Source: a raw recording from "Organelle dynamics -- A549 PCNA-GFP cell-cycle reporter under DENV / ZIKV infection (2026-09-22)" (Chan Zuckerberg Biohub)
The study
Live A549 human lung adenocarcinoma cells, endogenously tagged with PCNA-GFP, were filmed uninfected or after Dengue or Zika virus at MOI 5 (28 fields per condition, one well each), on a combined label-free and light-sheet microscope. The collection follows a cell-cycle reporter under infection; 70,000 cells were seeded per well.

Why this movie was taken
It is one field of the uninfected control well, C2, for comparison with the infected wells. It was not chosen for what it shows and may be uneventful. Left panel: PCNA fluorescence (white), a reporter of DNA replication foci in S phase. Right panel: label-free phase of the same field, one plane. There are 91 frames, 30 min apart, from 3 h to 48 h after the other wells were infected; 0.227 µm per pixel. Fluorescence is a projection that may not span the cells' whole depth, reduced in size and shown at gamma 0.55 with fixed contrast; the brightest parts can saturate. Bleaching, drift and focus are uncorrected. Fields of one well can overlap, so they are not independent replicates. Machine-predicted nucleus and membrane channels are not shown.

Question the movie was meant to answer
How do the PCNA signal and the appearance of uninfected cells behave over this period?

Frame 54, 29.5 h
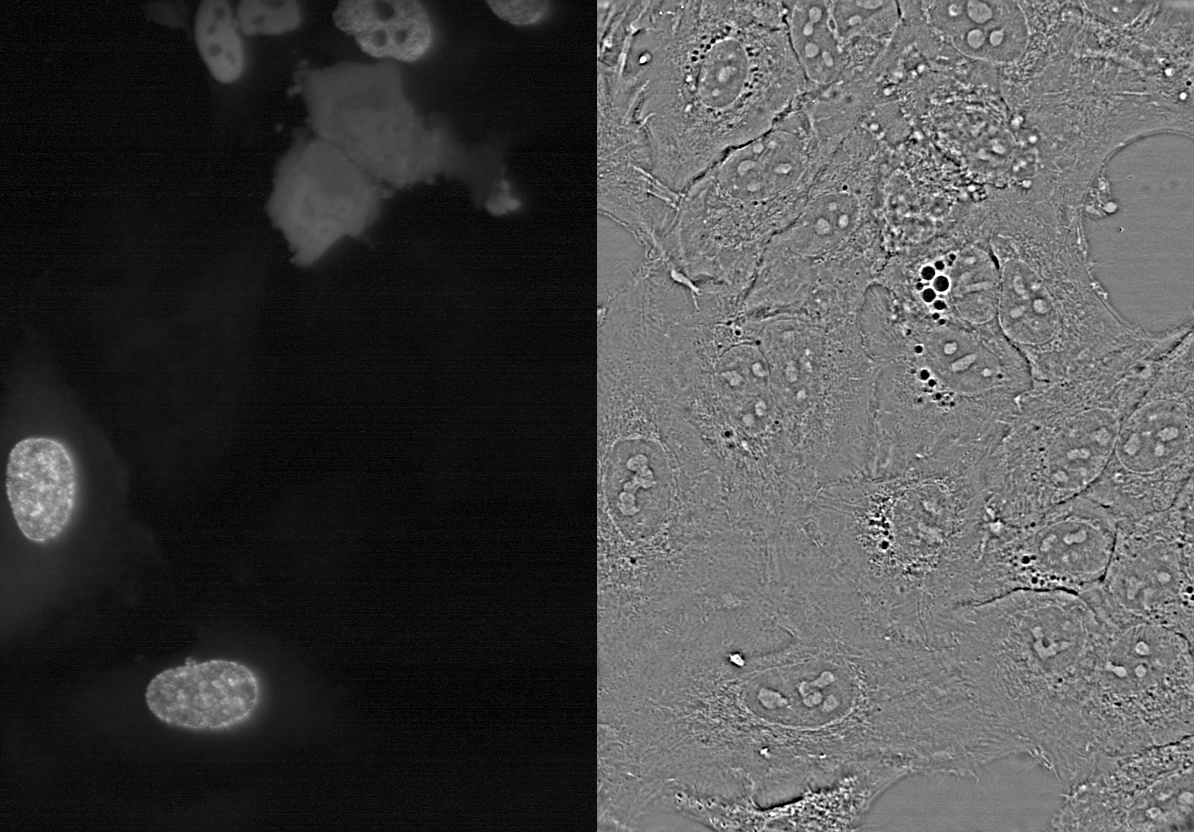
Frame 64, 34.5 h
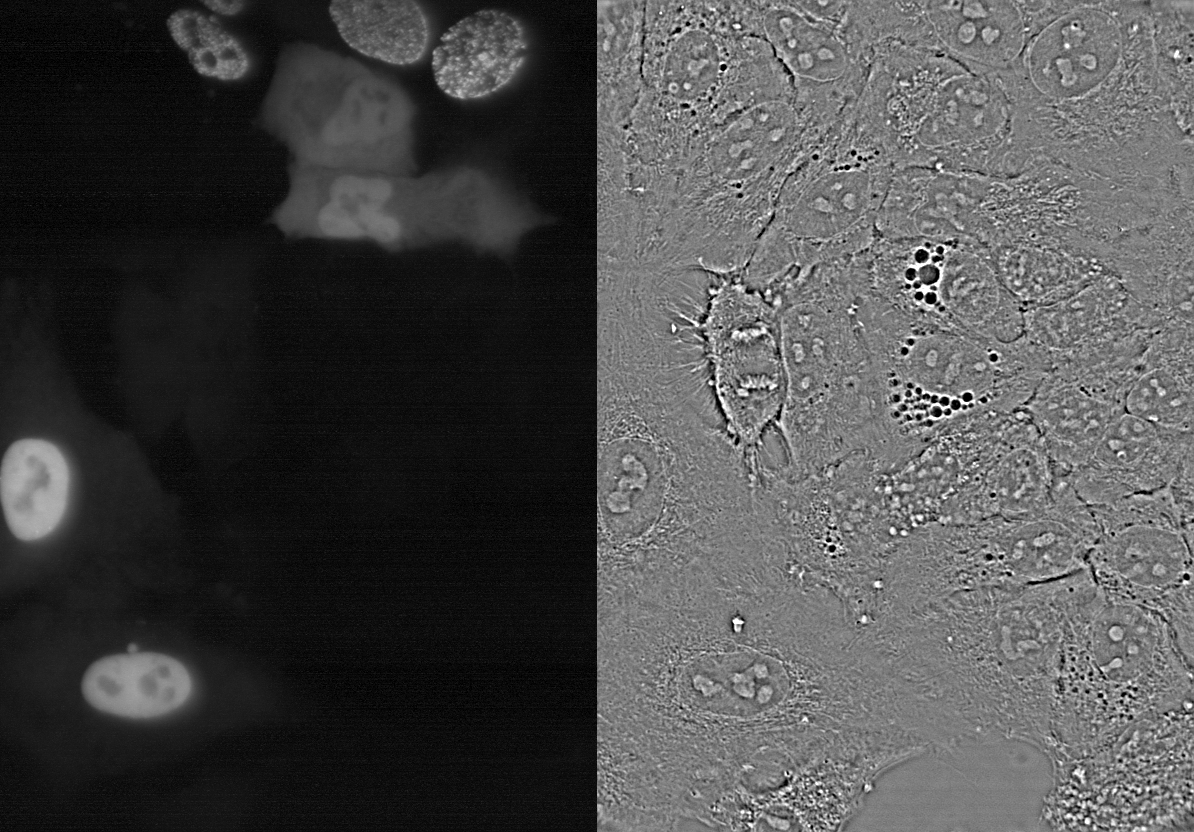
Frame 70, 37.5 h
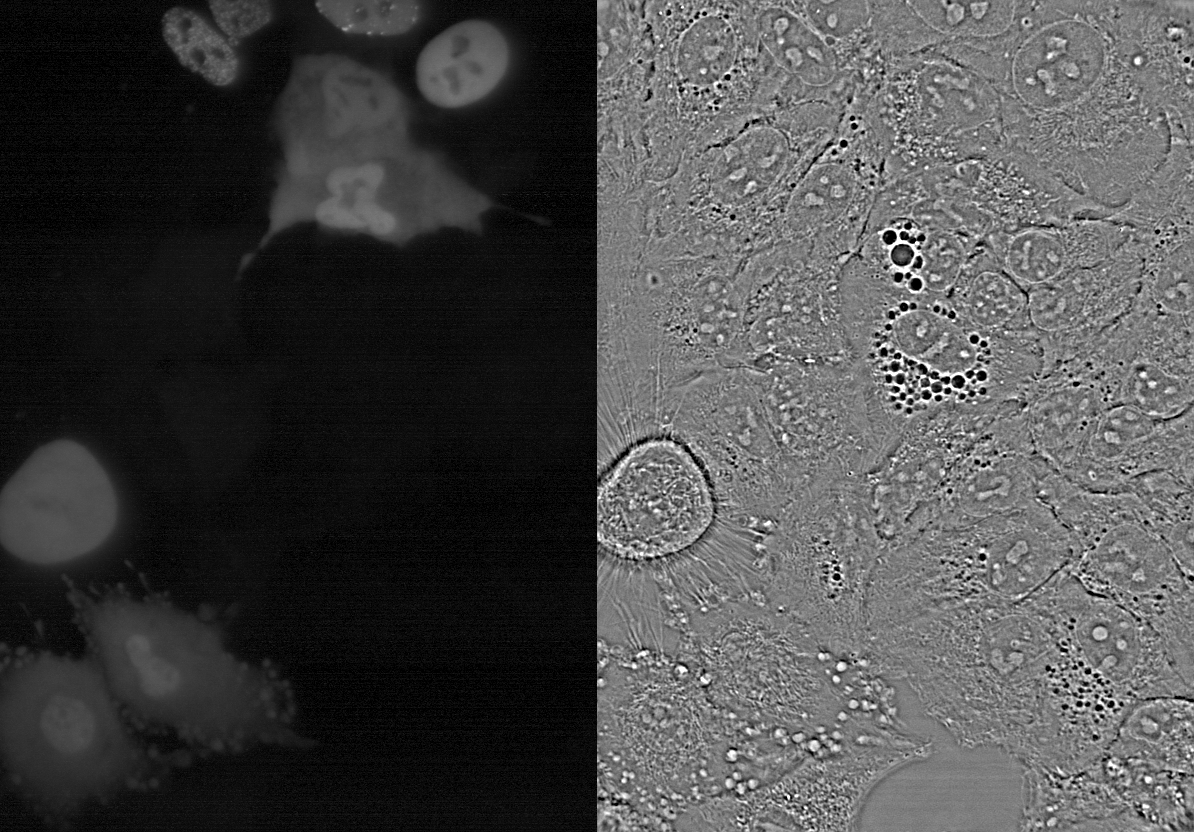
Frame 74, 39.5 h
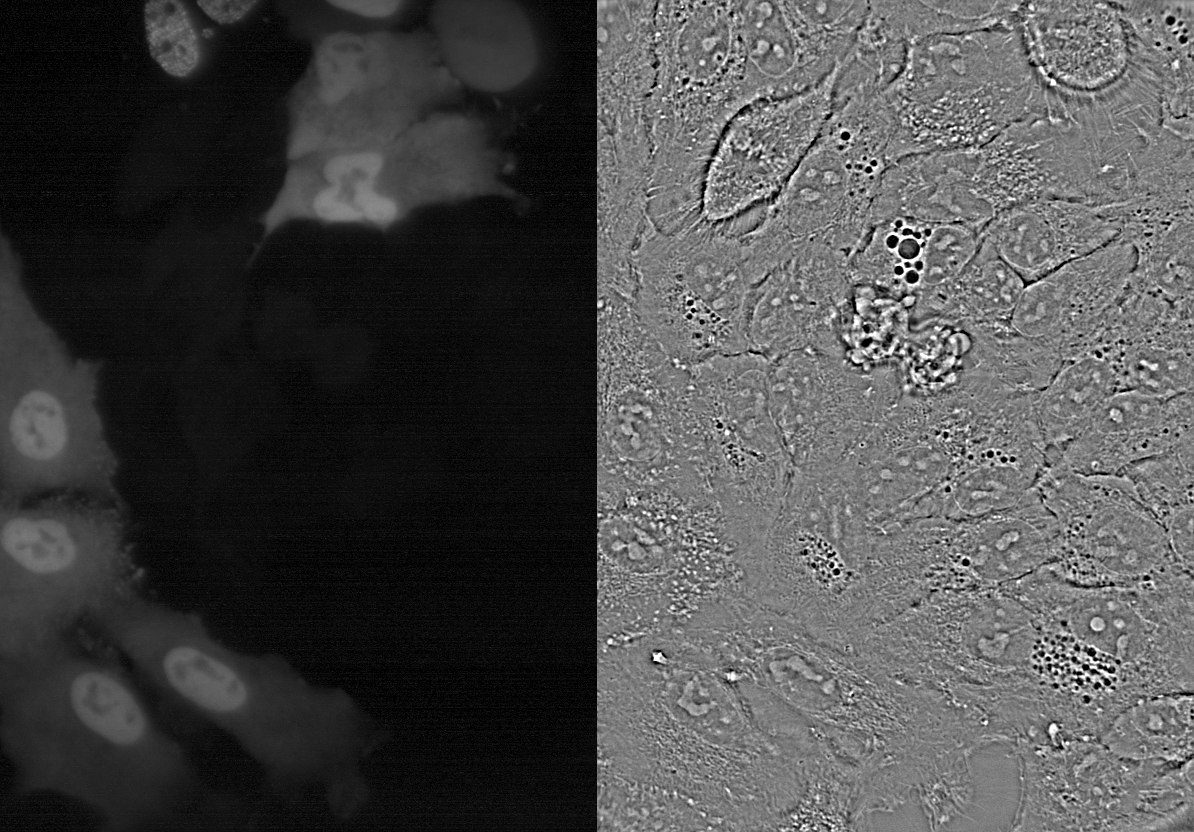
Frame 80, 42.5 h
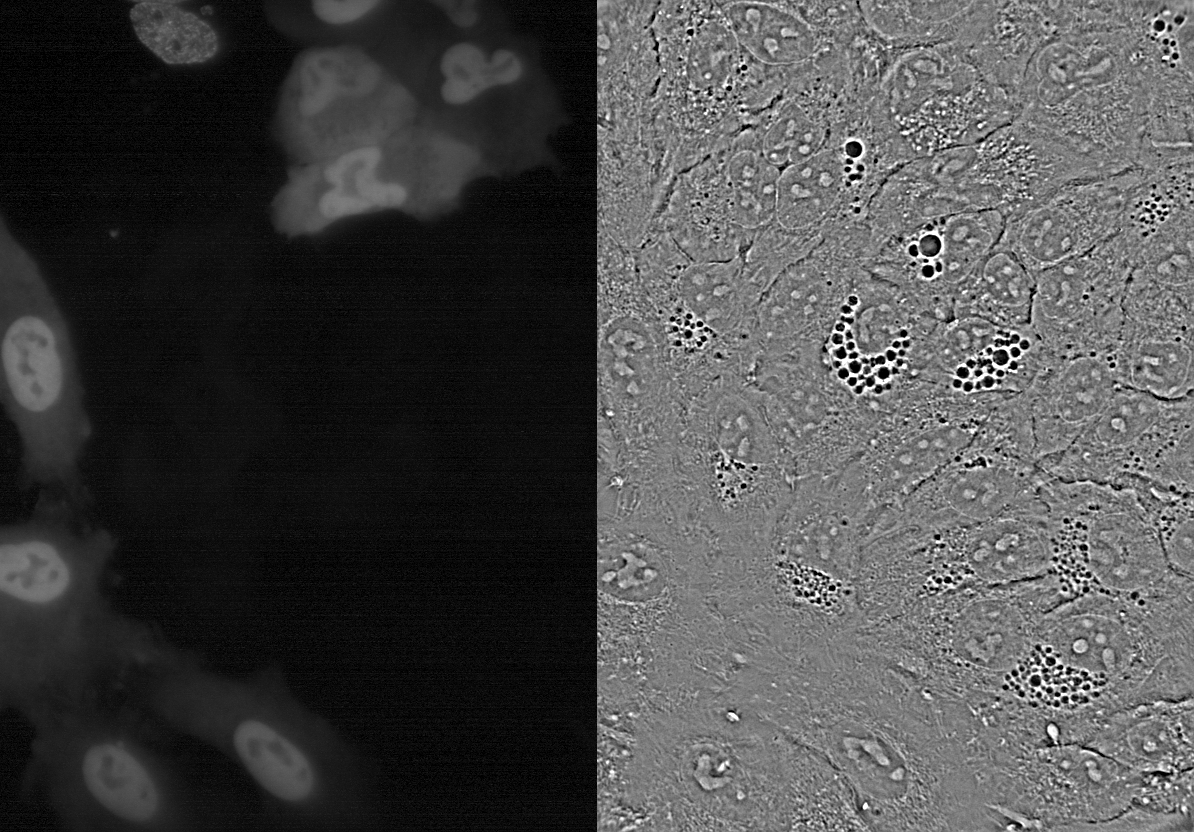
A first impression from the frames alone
Both sisters keep lobed nuclei, much cytoplasmic PCNA and no S-phase foci for 19.5 h after an outwardly normal division. Seen: both daughters (28.5 h) respread, but their nuclei stay irregular, one almost horseshoe- or H-shaped, PCNA stays abundant in the cytoplasm, and no foci form by 48 h. The lower daughters rebuilt oval nuclei with strong PCNA contrast within hours and entered S after 6–8 h. Inference: because both sisters share the defect, its cause probably predates or accompanies their mother's mitosis (unfinished replication, damage, or a spindle or envelope-assembly fault). Weak import could then keep PCNA and other S-phase factors out of the nucleus. Alternatively, a p21/p53-type G1 arrest could come first, with the low nuclear PCNA as its result.

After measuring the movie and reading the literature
Slow sister cells may simply be in long G1
Two newly divided lung cancer cells showed no DNA-copying spots for 19.5 hours, one with a clearly misshapen nucleus and both with much PCNA outside the nucleus, but other uninfected cells with one of these features at a time later copied their DNA, so an import failure is not shown.

No marker in this movie tests import, p21 or DNA damage, and filming stops at 19.5 h, so the cause of what follows is untested.

After an apparently normal S phase, G2 and quick division, both daughters of the middle tagged cell respread without forming replication foci to the last frame (2 of 2). The lower one has an H-shaped nucleus, visible in phase, and a steady nuclear/cytoplasmic PCNA ratio of 2.16 ± 0.10. The upper is irregular rather than plainly lobed, with a late ratio of 1.0-1.3 in hand-placed boxes; early values depend on method (1.3 by ring, 1.6-2.4 by box). The lower-field daughters used for comparison reach 4.8-5.3 by 6 h and enter S at 7-7.5 h.

Those fast daughters are not the whole population. Among seven other uninfected cells followed to S entry, chosen rather than sampled, three waited at least 17 h: one in this same field (at least 22 h) and two sisters in field 0010 (about 17 and 20 h). One of those sisters, H, held a ratio of 2.26-2.46, close to our lower sister, until foci appeared; its ratio then climbed to 9.8. So a low ratio need not bar replication, though this rests on one oval cell. Its sister measured 2.6-4.0, and the long-waiting cell in our field 5.3-9.3, so slow G1 does not automatically bring low nuclear PCNA.

Shape can also be separated from arrest. Lobed daughters appear in 3 of 4 other uninfected fields, and 2 of 2 tracked in field 0003 concentrated PCNA and replicated. Others in 0080 and in our field had not replicated 7-12 h after division, when filming ended. No cell that was both lobed and low in nuclear PCNA was seen to replicate, and the complete combination was found in 0 of 4 other fields, without a census.

The favoured inference is a shared long G1/G0 with an incidental nuclear shape (about 65%). The nearest work, in A549, finds about 21% of unperturbed cells entering a p21-dependent CDK2-low state after mitosis; twin arrests are known in RPE1. Only the coincidence of traits in one pair is left as new.

The projection may not span the cells' depth, and compact, thick cells put cytoplasm above the nucleus, so it could have lowered both ratios, especially the upper sister's. It could not create lobes seen in phase, and is unlikely to hide foci, since neighbouring nuclei show them sharply. The record reports none of this.

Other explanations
Weak nuclear import after faulty envelope assembly, about 10%: for, low N/C in both sisters and abnormal shape from frame 54, and points a, c and e; against, B's nuclear level rises from about 132 to 208-248, H replicated from an equal N/C, and lobed J and J2 concentrate PCNA. Not directly tested.

Inherited damage or missegregation causing both shape and arrest, about 12%: explains why both sisters share the state; no marker, and 30 min sampling without a DNA label cannot show lagging chromatin.

Measurement (thick compact cells, projection) as the main cause of low N/C, about 8%: very likely contributes in A; cannot explain B's phase-visible lobes or the lack of foci.

Senescence or dying, about 3%: no death by 48 h; senescence cannot be tested in this film.

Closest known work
Nearest: PMC11876327 (opened, passages): endogenous mRuby-PCNA in A549 with a CDK2 sensor; about 21% of unperturbed A549 cells go CDK2-low after mitosis, p21-dependent, with prolonged G0/G1. Same: cell line, PCNA timing, spontaneous long G1. Differs: passages read do not report nuclear lobing or cytoplasmic PCNA. Left as new: only the coincidence, in one sister pair, of long G1, low N/C and (in one sister clearly) a lobed nucleus.

PMC5364389 (opened, passages): RPE1; sister G1 lengths correlate (R=0.53), p21 levels correlate (R=0.81), 10 of 64 divisions give twin arrest with G1 over 600 min. Differs: cell type; no shape or N/C in passages read.

PMC5464964 (opened): PCNA lower in G1, rising at S entry; loss of nuclear PCNA marks quiescence, but not in confluent or starved HeLa. Differs: concerns abundance, not a lasting cytoplasmic pool; sister B's nuclear PCNA rose, so B does not show that quiescence marker.

PMC13672370 (abstract start only): nuclear deformation after mitotic slippage; here cytokinesis occurred.

PMC5069676 (abstract start only): PCNA export in leukaemia cells; a lead only.

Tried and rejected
Automatic segmentation of A jumped to B, then spread into cytoplasm; late 'A' values discarded. First hand boxes missed the nucleus in several frames and were redone. The 0010 upper-left track G merged badly and was not used. The 0003 sister K reached N/C about 6; its focus-index hits at frames 68 and 72 (maximum 0.36) come from its mask merging with J, so K is not counted as entering S. Total PCNA was not used because masks merge with neighbours. Two searches for cytoplasmic PCNA with G1 delay found no direct match. The earlier version of this report called both 0010 sisters low-N/C controls; only H was measured so.

